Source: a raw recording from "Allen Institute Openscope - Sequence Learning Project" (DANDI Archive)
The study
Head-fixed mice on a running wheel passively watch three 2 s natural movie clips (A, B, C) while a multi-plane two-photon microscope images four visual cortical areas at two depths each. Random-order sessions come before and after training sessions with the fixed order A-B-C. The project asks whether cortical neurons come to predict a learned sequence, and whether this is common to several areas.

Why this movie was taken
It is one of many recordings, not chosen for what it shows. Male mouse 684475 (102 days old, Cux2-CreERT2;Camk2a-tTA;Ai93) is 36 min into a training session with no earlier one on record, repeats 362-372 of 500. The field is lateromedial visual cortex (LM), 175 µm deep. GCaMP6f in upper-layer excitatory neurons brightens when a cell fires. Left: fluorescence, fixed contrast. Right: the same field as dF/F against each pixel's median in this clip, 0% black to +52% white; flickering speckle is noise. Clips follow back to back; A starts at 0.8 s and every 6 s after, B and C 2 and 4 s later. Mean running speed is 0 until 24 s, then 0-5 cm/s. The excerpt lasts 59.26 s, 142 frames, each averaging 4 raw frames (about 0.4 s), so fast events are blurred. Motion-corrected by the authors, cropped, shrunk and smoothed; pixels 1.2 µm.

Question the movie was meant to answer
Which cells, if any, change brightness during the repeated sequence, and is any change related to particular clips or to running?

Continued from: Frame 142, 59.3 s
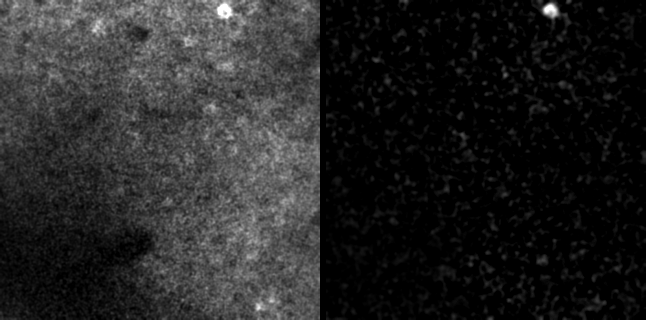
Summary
In LM, layer 2/3 excitatory neurons fire sparse, brief bursts. Calcium entry brightens GCaMP6f, and clearance usually dims a cell within about a second. The bursts form a relay, present from the first cycle, with small groups taking turns at particular points in A-B-C. An upper-left neuron fired about 1 s into all ten A clips (1.7 to 55.9 s). Larger A groups, including a dendrite-bearing neuron, appeared during running (26.1, 31.9, 50.0 s). The neuron below the centre fired just after B onset (15.1, 26.9, 33.2, 39.1, 51.3, 57.2 s). A cell beside the shadow fired late in all ten B clips (4.2 to 58.4 s), often with a cell above the centre or a right-hand partner, and most of this group shut down early in C. Left-hand and lower cells fired late in C (24.4, 42.4, 48.3 to 48.8, 54.2 s). The corner neuron rose about 1.1 s into six C clips, and the top-edge neuron responds in A and, more weakly, in C.

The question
Mostly answered. About 30 of 47 active sources repeat at the same phase of the 6 s sequence, and none does so if the movie is cut at 5 or 7 s. The best cases are the upper-left neuron (ten of ten A clips), the shadow cell (ten of ten B clips) and the neuron below the centre (nine of ten B onsets, one weak). These responses occur while the mouse is still, so running is not required. The fixed order alone cannot separate clip drive from learned prediction. In a random-order recording of the same field one day earlier, before any A-B-C training on record, the upper-left neuron answered six of six A clips, the neuron below the centre six of six B clips and the left-hand cell nine of eleven C clips, whatever came before. Visual drive by the clip is therefore enough; a smaller added effect of prediction is not excluded. A responses grew with running: the eight clearest A cells peaked at 12 to 28% on average in the first four, still A clips, 32 to 43% in the first running bout, 23% when the mouse stood still (42 to 48 s) and 44% when it ran again. In other mice, running raises some cells and lowers others in every visual area studied (PMC8967903).

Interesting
1. Three curved segments lit together at 33.2 s and vanished by 34.0 s with no identified soma. In the random-order recording two of them lit together without a clear third, so they may belong to one dendrite and the third to another branch or cell. I am fairly sure the signal is calcium, but unsure of its source. Fast volumetric imaging with sparse labelling would trace the parent.

2. The right-hand A neuron's dendrite dimmed while its soma stayed bright (32.4 and 50.4 s). Faster clearance in thin processes could explain this, but the soma was above the display limit, and at 37.8 to 38.2 s both stayed up together. I have low confidence. Full-rate, unclipped traces, normalised to peak, would compare decay constants.

3. The A group grew, shrank and grew again with two running bouts, which argues against slow drift over time. Yet the dendrite-bearing neuron fired strongly at 44.1 s with the mouse still, so running may scale the group without gating it. I am moderately confident, with only ten clips and clipped peaks. Test it with all 500 repeats, pupil size and the random-order sessions.

